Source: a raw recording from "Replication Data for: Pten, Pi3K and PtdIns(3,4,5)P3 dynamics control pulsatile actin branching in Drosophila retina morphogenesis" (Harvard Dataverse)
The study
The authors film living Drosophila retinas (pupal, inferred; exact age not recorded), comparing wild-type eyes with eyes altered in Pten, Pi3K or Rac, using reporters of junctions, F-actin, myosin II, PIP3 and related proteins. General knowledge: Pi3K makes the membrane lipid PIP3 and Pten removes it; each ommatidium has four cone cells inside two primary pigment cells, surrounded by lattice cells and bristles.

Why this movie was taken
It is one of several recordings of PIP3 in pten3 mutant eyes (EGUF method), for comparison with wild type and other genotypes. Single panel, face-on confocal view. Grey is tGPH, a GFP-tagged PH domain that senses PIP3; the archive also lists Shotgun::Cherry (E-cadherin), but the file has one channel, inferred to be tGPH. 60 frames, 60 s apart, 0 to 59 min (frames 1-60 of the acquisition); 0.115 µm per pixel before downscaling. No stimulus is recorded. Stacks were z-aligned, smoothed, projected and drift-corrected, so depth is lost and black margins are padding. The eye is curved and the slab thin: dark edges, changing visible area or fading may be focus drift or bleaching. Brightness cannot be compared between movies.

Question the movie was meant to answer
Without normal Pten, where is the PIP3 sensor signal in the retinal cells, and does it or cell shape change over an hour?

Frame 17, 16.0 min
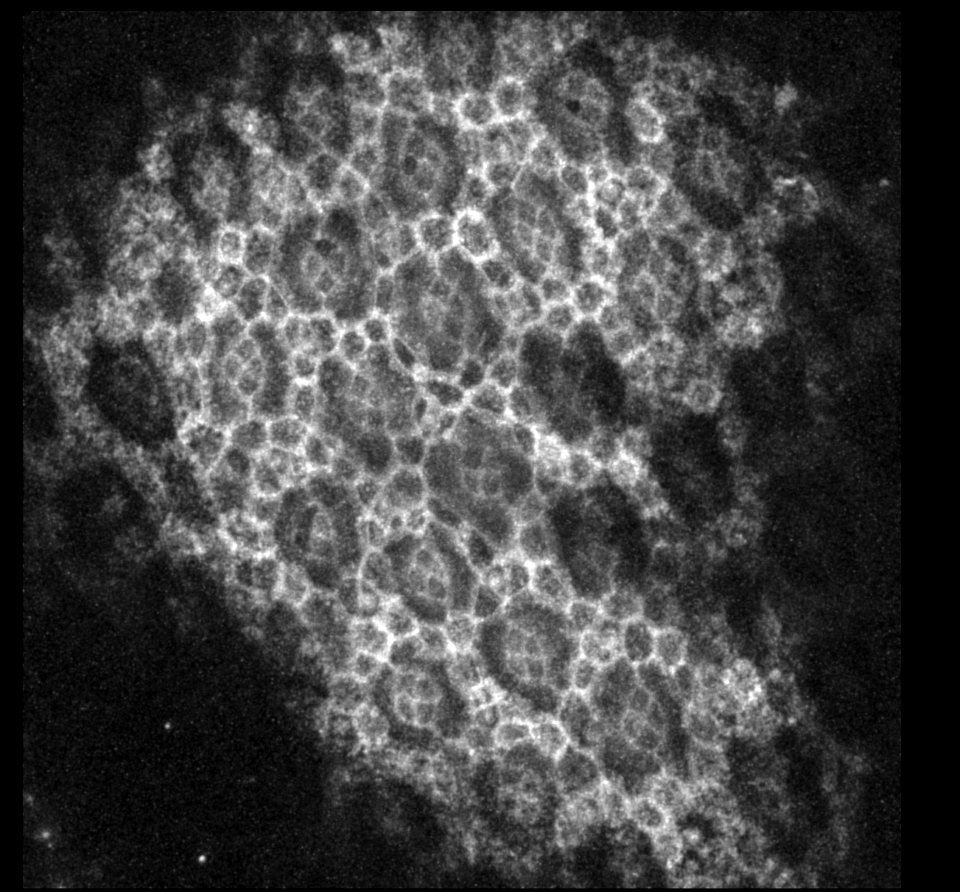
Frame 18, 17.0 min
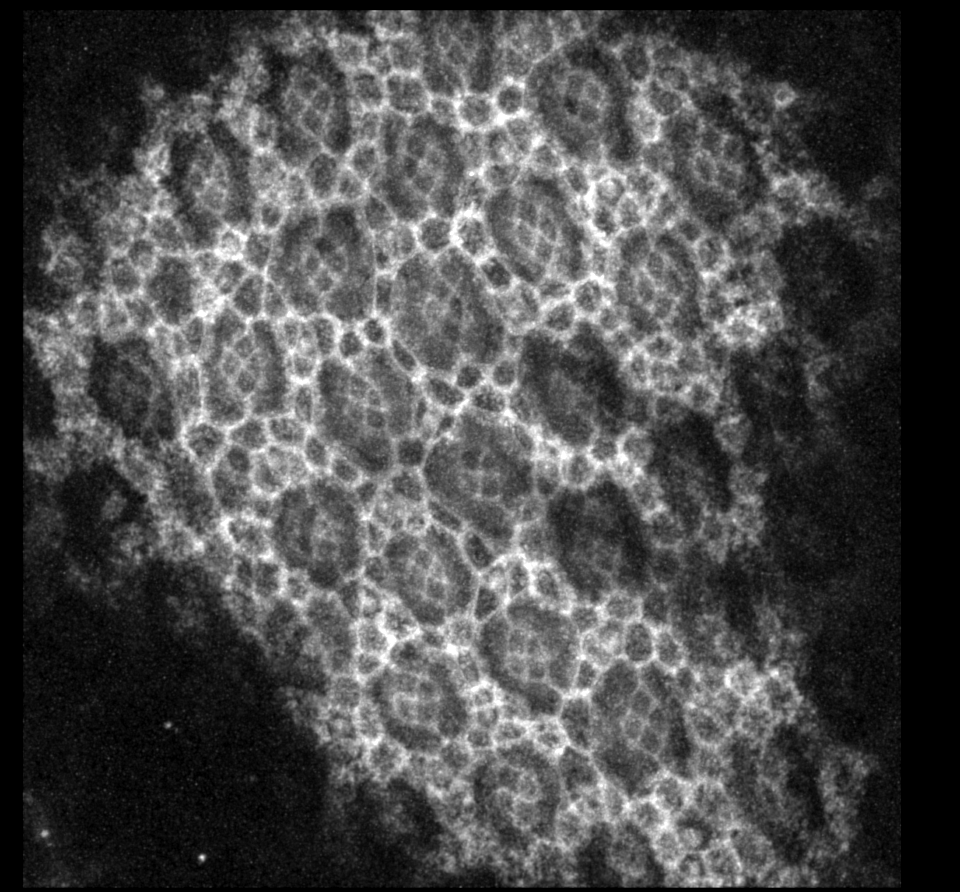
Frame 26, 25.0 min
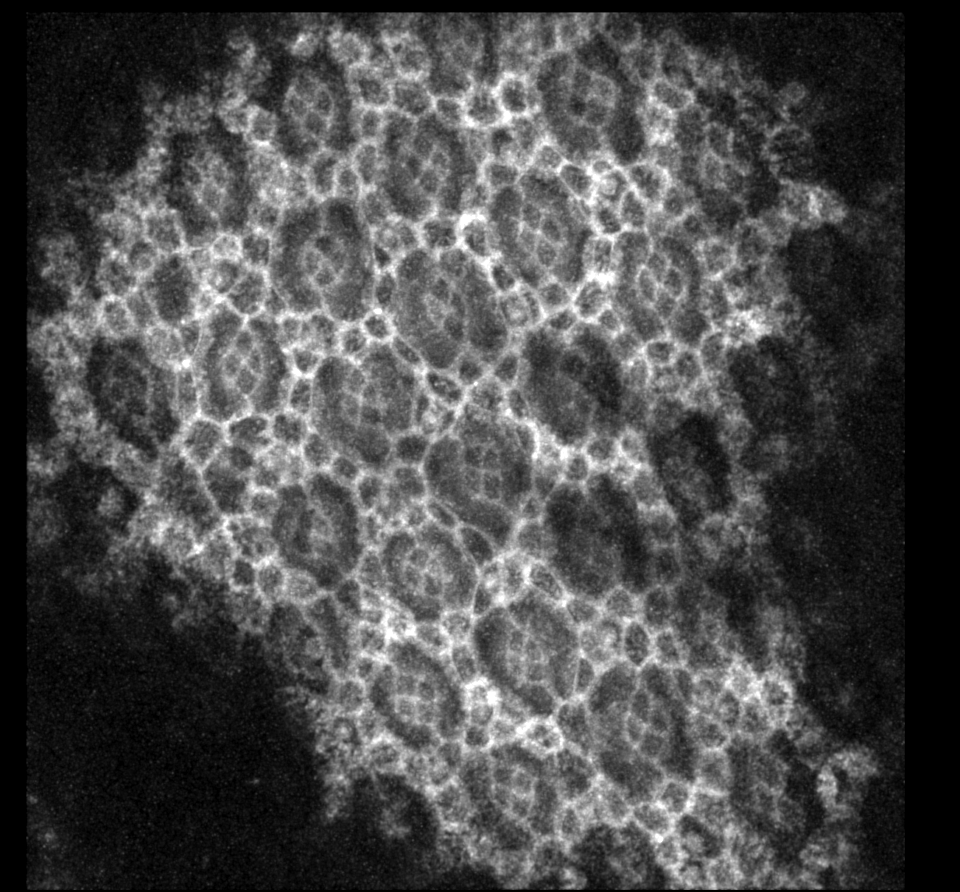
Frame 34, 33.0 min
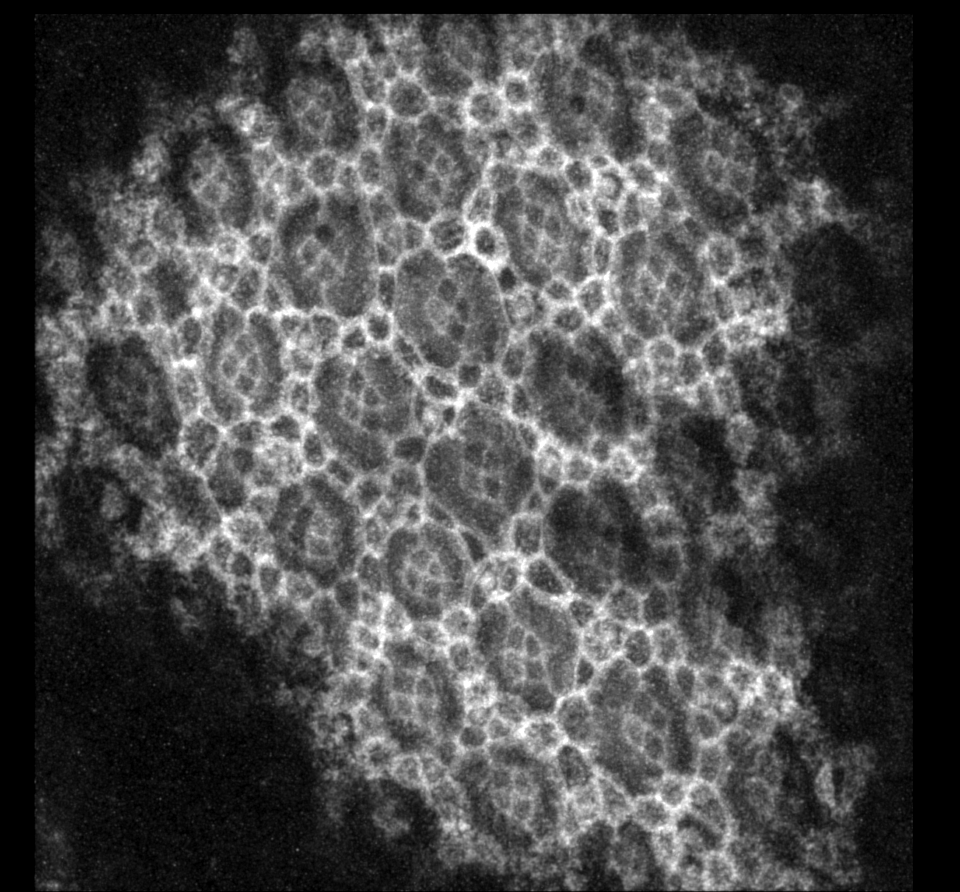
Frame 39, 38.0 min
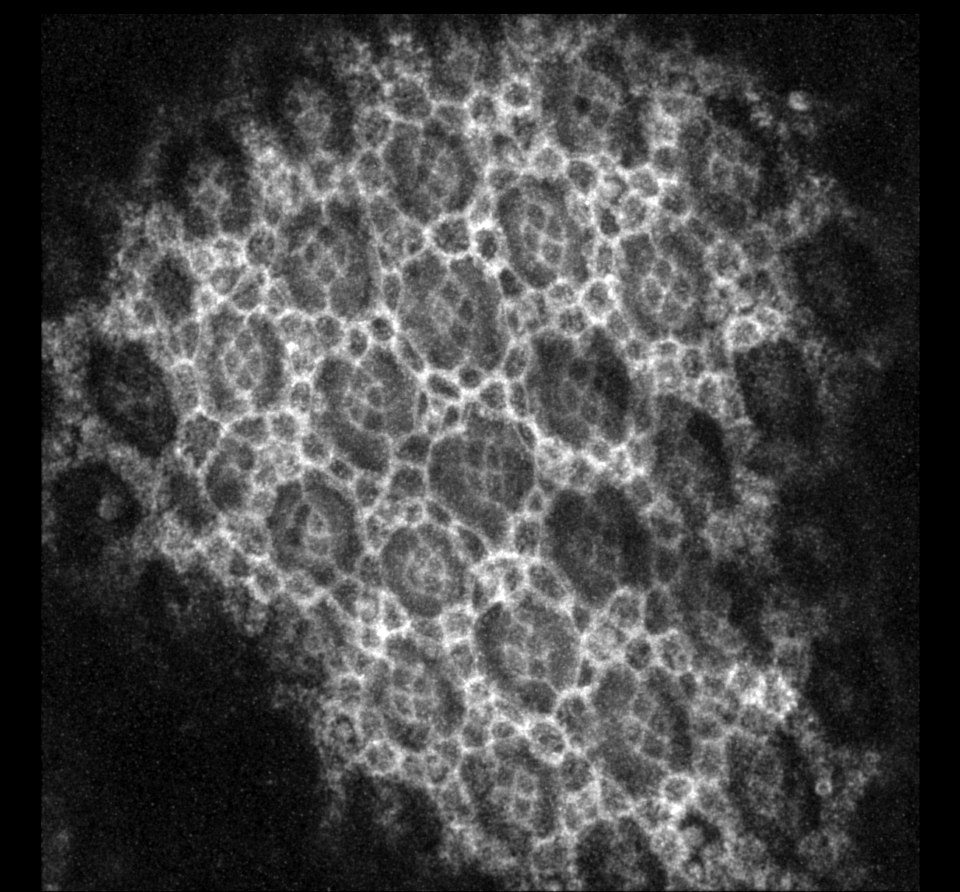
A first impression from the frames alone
A four-way vertex waits about 13 minutes, then resolves and stays resolved without normal Pten. Seen: a lattice-lattice contact halves by 16 min, collapses by about 19 min, stays a four-cell point until about 32 min, then opens as a lattice-primary contact that lasts to the end. Established: work in other fly pupal epithelia reported that Pten supports lengthening and stability of new junctions during rearrangement. Inference: the mutant retina may delay the vertex-to-new-contact step without blocking it. The long wait may also be ordinary for lattice cells, and one event cannot show a delay.

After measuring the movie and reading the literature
One slow cell-neighbour swap, not shown abnormal
In one living fly retina lacking normal Pten, two small lattice cells lost contact and about 16 minutes later a third lattice cell and a pigment cell were resolved touching and stayed so; this was the slowest of 28 swaps detected in that movie, and rough counts did not show that such waits are commoner than in two wild-type eyes.

First, what is missing. A claim that loss of Pten delays these exchanges needs hand-curated, age-matched waits in both genotypes, with E-cadherin stacks. That could not be done, and the rough comparison available shows no clear difference.

The neighbour exchange itself is real: one event in one movie. Two lattice cells above the central ommatidium share a contact of about 20 pixels; it halves by 15-16 minutes and is gone at 17 minutes. At 33 minutes the lattice cell beneath and the primary pigment cell above are first resolved as neighbours, and remain so in all 27 remaining frames. A second, whole-field segmentation gives the same 16-minute interval.

Whether the cells waited at a stationary point is not established. The two separating cells keep moving apart, from 34 pixels at the loss to 47 at the gain and 62 at the end, while the bright zone between them widens and a diffuse patch covers the site at 27-30 minutes. I infer that the new contact may have been growing unresolved. The raw stacks were smoothed and projected by the authors, and I smoothed over about one frame and carried cell labels between frames; together these could hide a short contact, lengthen the apparent wait and shift its limits by a minute or two. They are unlikely to have created the exchange, which persists. The widening profile may cross the primary cell's wedge above the vertex, so a fixed point is not excluded.

The long interval is not typical. In this eye 21 of 28 detected exchanges resolve within 5 minutes, with a median of 2; the focal one is the longest. Medians are 2, 2 and 1 minutes in three pten eyes and 1 and 1 in two wild-type eyes; waits of ten minutes or more are 11 of 76 and 7 of 56. The evidence against my reading is this: by eye, two of three long pten movie_2 hits are credible lattice exchanges (16 and 28 minutes), but only one of six long wild-type hits is plausible (12 minutes). The automatic lists therefore contain enough errors to hide a modest effect, and the wild-type lattices look more mature.

The nearest paper opened describes slow wild-type cone-cell exchange in the fly retina with a four-way stage (PMC8180261). What is left is one lattice-cell example in a pten eye. The dataset record does not mention it, and the source paper was not found. The recalled Pten work on junction lengthening was not located and is not used as evidence.

Verdict: a real and stable exchange, probably ordinary; a Pten-dependent delay is not supported, nor excluded.

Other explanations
1. Pten loss delays the vertex-to-new-contact step, perhaps in a subset of exchanges, about 0.15. For: the points just listed (focal 16 min; credible 16 and 28 min in movie_2, versus 12 min in wild type by eye). Against: median waits 2, 2, 1 min in three pten movies versus 1, 1 in two wild types; waits of 10 min or more 11 of 76 (3/28, 3/19, 5/29) versus 7 of 56 (5/34, 2/22). The counts include errors on both sides (at least one of the pten 11 is a cone-cell event; most wild-type long hits inspected are errors), so they neither show nor exclude a difference. The 28-min event's new contact is only 5 px, at the detection threshold. Ages are unrecorded, and wild-type lattices look more mature. 
2. A truly stationary four-cell point, independent of genotype, about 0.1. For: 16 frames with neither contact resolved. Against: continued separation. 
3. Focus or projection artefact with no exchange at all, about 0.05. Against: stable registration, persistence for 27 frames, visible cell interiors moving apart.

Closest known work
Nearest opened: PMC8180261 (passages read), wild-type fly retina cone-cell exchange with a defined four-way vertex stage, over about 10 h. Same: slow exchange in the retina with a four-way stage. Differs: cone cells; the passages read contain no Pten test. Left as new here: one lattice-cell example in a pten eye. 
PMC5703647 (passages read): fly notum neighbour exchange, reversible and not in discrete steps. Same: continuous exchange. Differs: tissue; passages returned did not concern Pten. 
PMC6894751 (passages read): Sidekick mutants show about 1 min delay in T1 resolution in the embryo; rosettes get stuck. Same: a gene affecting vertex resolution. Differs: gene, tissue, timescale. 
PMC11500814 (abstract only): transiently stable fourfold vertices in a vertex model. 
Pten supporting new-junction lengthening in another fly pupal epithelium (Bardet and colleagues, 2013) is from memory; not returned by searches, not opened, a lead only.

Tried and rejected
Other locations were first examined as the possible event; the 46-49 exchange was rejected because its contact is lost only at frame 32. The detector recovers the focal event (positive control), but its longest hits elsewhere include cone-cell and primary-cell fragments and border errors, so counts are descriptive and no significance test was made. Exchanges lost without a detected new contact (17 in the main movie, 21 and 15 in the other pten movies, 23 and 18 in wild type) were left out of the waits, which may bias them short; many may be tracking errors. Two runs failed with code errors and one script did not compile. E-cadherin was not measured: the wild-type red channel has many bright puncta, so the sensor channel was used for all. File pixel size after downscaling is unknown, so lengths are in pixels; wild-type images were enlarged 1.4-1.5 times to match ommatidial spacing approximately. Tool calls ran out before further curation.

